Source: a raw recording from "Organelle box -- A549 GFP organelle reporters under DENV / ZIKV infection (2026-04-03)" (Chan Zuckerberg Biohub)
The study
Live A549 human lung adenocarcinoma cells, each well carrying one GFP-tagged organelle marker, were filmed every 6 h on a spinning-disk confocal in two uninfected wells, one Dengue-virus well and one Zika-virus well. The collection allows organelles to be compared across these conditions.

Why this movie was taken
It is one field of uninfected control well A4, one of 17 uninfected fields with this marker. Left: GFP-tagged RPL36, a ribosome marker, as a maximum projection that may not span the cells' whole depth; gamma 0.7, and the brightest parts can saturate. Right: label-free phase of the same field, one plane, reconstructed from brightfield. Scale 0.352 µm per pixel (each panel about 210 µm wide). There are only 4 frames, at 0, 6, 12 and 18 h after the first; in the infected wells filming began a few hours after virus was added. Contrast is fixed; bleaching, drift and focus are not corrected. Cells can move, divide or detach unseen between frames, and fields of one well may overlap. Nobody chose this field for what it shows, so it may be uneventful.

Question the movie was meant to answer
Without virus, what do the RPL36 signal, cell shape and cell number look like over 18 h, and does anything change, as a baseline for the infected wells?

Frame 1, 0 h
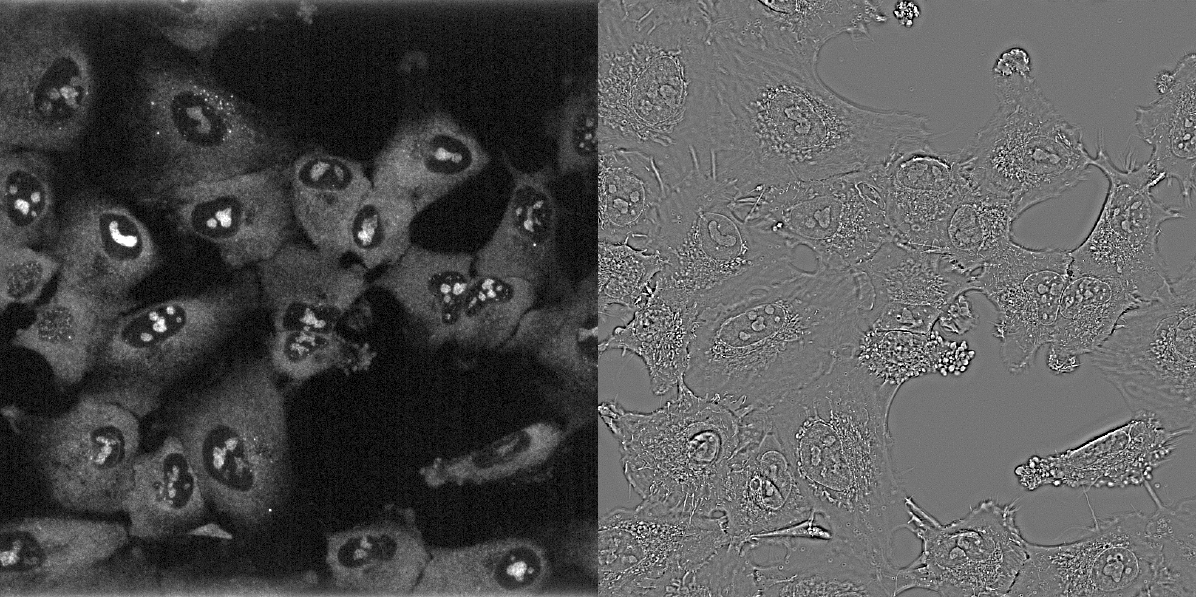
These A549 lung carcinoma cells are running a ribosome production line, and RPL36-GFP marks both ends of it. RPL36 belongs to the large (60S) subunit: it is made in the cytoplasm, imported into the nucleus and built onto rRNA in nucleoli, then exported in the pre-60S particle to join translating ribosomes. The tagged protein fits that route, with bright nucleoli, dark nucleoplasm and a diffuse cytoplasmic signal, so little of it appears to linger between assembly site and cytosol. GFP alone cannot separate finished ribosomes from free protein or measure translation.

The roughly two dozen cells form a loose, subconfluent sheet, with about a sixth of the substrate still open to move or grow into. Most are flat and well spread, and their nucleoli range from one intense curved body to several small round ones, a spread that probably reflects cell-cycle stage and expression level. Two adjacent cells at the left edge have granular nuclei without distinct nucleoli; they may be recent daughters rebuilding them. One large cell carries perinuclear puncta, possibly lysosomal or aggregated material. A cell in the central cluster and an isolated elongated cell have blebbed margins, suggesting contraction or stress even without virus. The central one is pressed along a straight border against a neighbour, and both have broken-up nucleoli, so it may instead be a daughter still blebbing after division.

The next 18 h will show how much these features vary by themselves, the baseline for judging Dengue and Zika effects.

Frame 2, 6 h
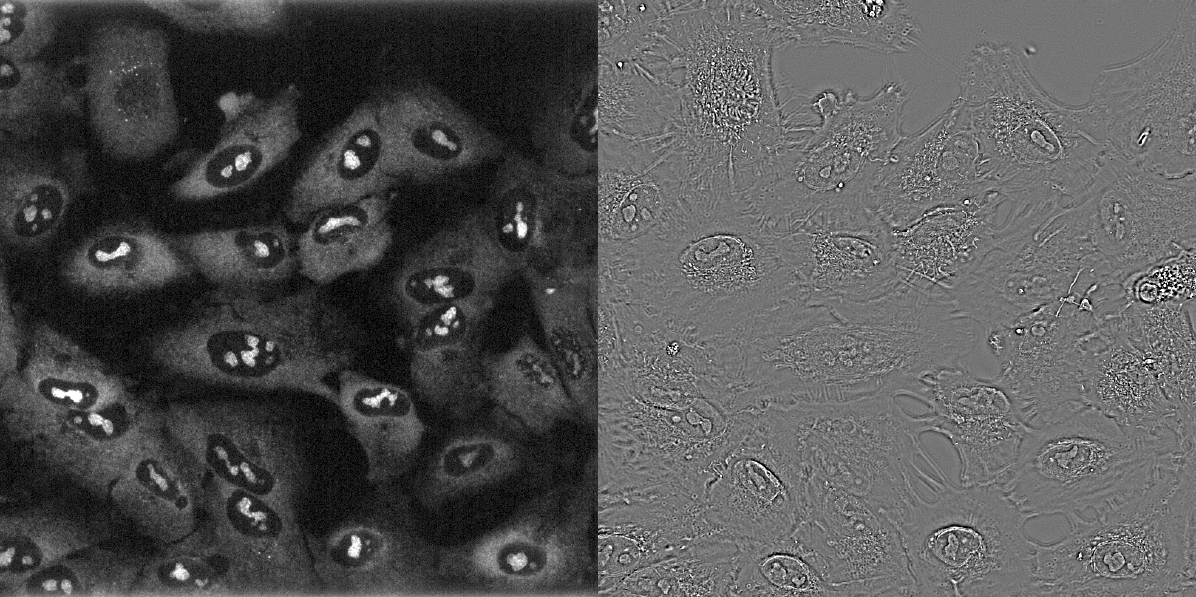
One cell at the top appears to be entering mitosis while its uninfected neighbours spread, shrinking the open substrate from about 17% to 6% of the field. Its nucleoli are gone, and RPL36 has leaked into the nuclear area, leaving only a faint shadow at about two-thirds of the cytoplasmic level. Phase shows short, worm-like bodies there, possibly condensing chromosomes, which would fit prophase or prometaphase. Its perinuclear puncta resemble those of a large cell seen nearby at 0 h, perhaps the same one.

Nucleolar loss and rebuilding seem tied to division. At the right, two adjacent cells with dim, broken-up nucleoli, probably fresh daughters, lie near where one cell with a bright nucleolus sat at the edge. Division itself went unseen. The granular nuclei at the left edge are gone; a pair with compact, bright nucleoli lies some way off and could be the same cells after rebuilding, but a cell that already had a distinct nucleolus at 0 h is a closer match for one of them.

The cells with one curved nucleolus and with about five seem to keep those patterns, but the nucleoli themselves help identify them, so a lasting individual trait is only a guess.

The blebbed elongated cell is no longer seen; a spread cell with similarly dim nucleoli lies nearby, so that blebbing may have been transient. A dense, refractile body at the right edge lies over a neighbour and adds little RPL36 beyond one bright speck, so it is more likely a dead cell than a mitotic one.

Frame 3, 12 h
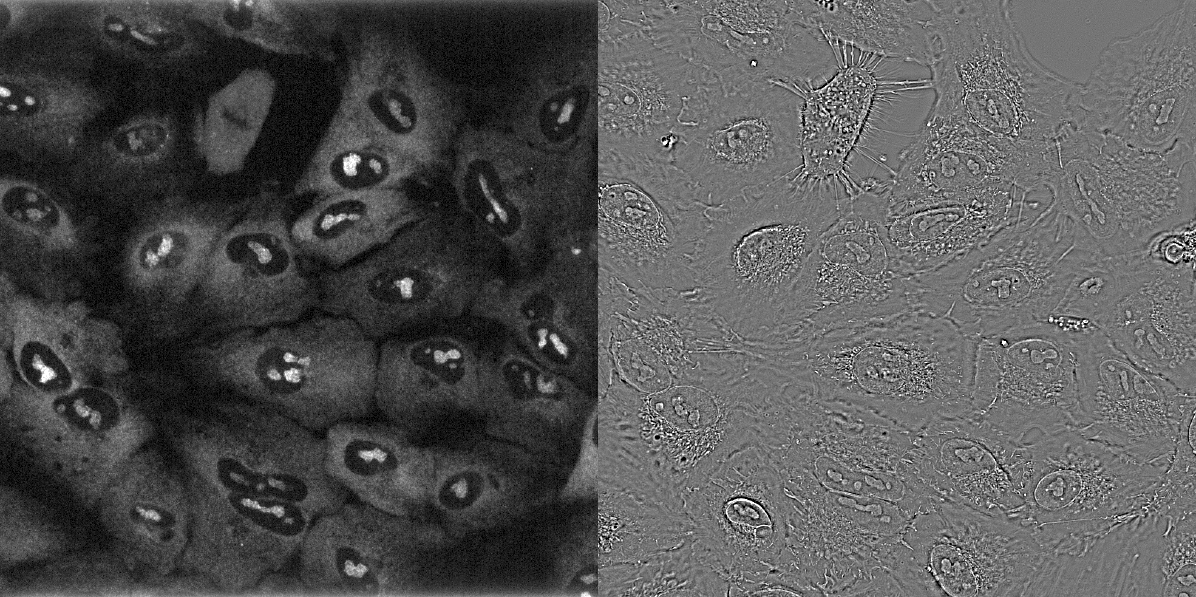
One cell near the top has entered mitosis and appears to be in metaphase. It has pulled in its margins but stays tethered by radiating retraction fibres. Its RPL36 is now diffuse, without nucleoli, and broken only by a dark slanted bar, probably the chromosome plate seen edge-on and excluding ribosomes. In other cells, mitotic CDK1 shuts down rRNA synthesis and nucleoli disperse (PMC4449194). Its position and similarly bright cytoplasm suggest it is the cell that had two bright nucleoli at 6 h, so this loss may have taken under 6 h.

The pair at the right has rebuilt its nucleoli: two adjacent cells, close to where the broken-up nuclei lay, now hold compact bright bodies in darker nucleoplasm. This supports the recent-daughter reading and puts the rebuilding within about 6 h. The nucleolus-free cell at the top is gone. A small cell with a dim nucleolus and a few faint perinuclear puncta lies near its place and may be a daughter; a second dim cell farther left was already there at 6 h, so it is not the sister.

Interphase neighbours keep distinct nucleoli as they spread and leave only about 2% of the substrate open, with little net change in nuclear number. The dense body at the right edge is still refractile and now partly cut off by the field; it has not respread or divided, favouring death over mitosis.

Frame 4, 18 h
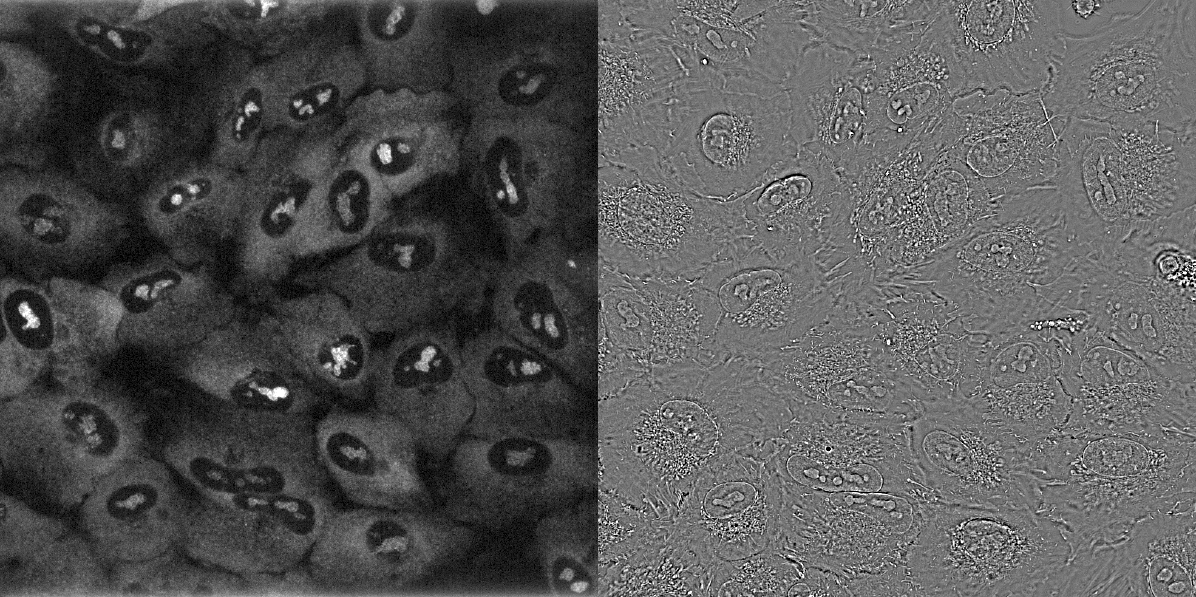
The mitotic cell at the top has probably completed division, and its daughters have resumed ribosome assembly. Two well-spread cells now sit where it was tethered, its retraction fibres are gone, and RPL36 has left its diffuse mitotic distribution for several bright nucleoli in dark nucleoplasm. Nucleolar rebuilding therefore fits within 6 h. In other cells, falling CDK1 activity restarts rRNA synthesis, and small nucleoli later fuse.

In the centre, two cells, one with a branched nucleolus and the other with a lobed one, occupy the area where a single large cell with about four nucleoli lay. They could be its daughters, but division went unseen and migration could also explain them.

Spreading neighbours have closed most remaining gaps, and nuclear number is slightly higher. The dense remnant at the right edge has neither divided nor respread, further favouring death. The uninfected baseline is thus a growing, mobile sheet: nucleolar loss and recovery accompany division, with no lasting field-wide change in RPL36 distribution.

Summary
RPL36 is built into large ribosomal subunits in nucleoli and works in the cytoplasm, so its GFP tag marks assembly sites and the cytoplasmic pool, though not translation rate. Interphase cells keep bright nucleoli, dark nucleoplasm and diffuse cytoplasm at every time point; whether individuals retain their nucleolar shapes is not established, because cells could only be followed loosely.

At 0 h the A549 cells form a loose sheet; some margins bleb, and two adjacent cells have granular nuclei, possibly new daughters whose later fate is uncertain. At 6 h a cell at the top has lost its nucleoli and appears to be in early mitosis, and a pair at the right has broken-up nucleoli. By 12 h that pair has compact nucleoli again, the clearest sign of rebuilding after a probable division. At 12 h a metaphase-like cell, tethered by retraction fibres, has dispersed its nucleoli and apparently excludes RPL36 from its chromosome plate. By 18 h two interphase cells, probably its daughters, occupy that site with bright nucleoli. Meanwhile, the cells spread until almost no bare substrate is left. A dense, refractile body at the right edge from 6 to 18 h is probably a dead cell.

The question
Partly answered. Uninfected cells keep the same nucleolar and cytoplasmic RPL36 pattern at 0, 6, 12 and 18 h; the clear departures (0, 6 and 12 h) fit mitosis or its aftermath, and those that could be followed were gone by the next time point. Shape changes from loosely spread with some blebbing (0 h) to a closed, flat sheet (18 h): open substrate falls from about 17% to 6%, 2% and almost none. Two other uninfected fields, one from each well, close their gaps in the same way. Visible nuclei rise from the mid-twenties to about 30, but migration and edge losses prevent a growth rate. Blebbing, dim or granular nucleoli and a probable death occur without virus, so none alone indicates infection. Modest intensity changes cannot be interpreted because bleaching, focus and cell thinning are uncorrected. One field cannot give the well's variability.

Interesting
1. Two close, elongated nuclei in the lower centre stay together from 6 to 18 h with no clear border between them. They may share one cytoplasm after failed cytokinesis; a single large nucleus lay nearby at 0 h. Moderately sure of the pairing, unsure of the origin. Test with a membrane marker, DNA stain and 10-minute imaging.

2. The nucleolus-free cell at 6 h carries puncta, as did a large cell nearby at 0 h. They may be one cell carrying lysosomal or aggregated RPL36 into mitosis; one possible daughter at 12 h has a dim nucleolus and a few faint perinuclear puncta. Low confidence. Test with LAMP1 co-labelling and lineage tracking.

3. Neighbouring nuclei, such as the central-right pair at 0 h, often have similar nucleoli. Sisters may inherit nucleolar organisation or simply share cell-cycle stage. Low confidence. Test by comparing tracked sisters with stage-matched unrelated cells, using FUCCI and an rDNA label.

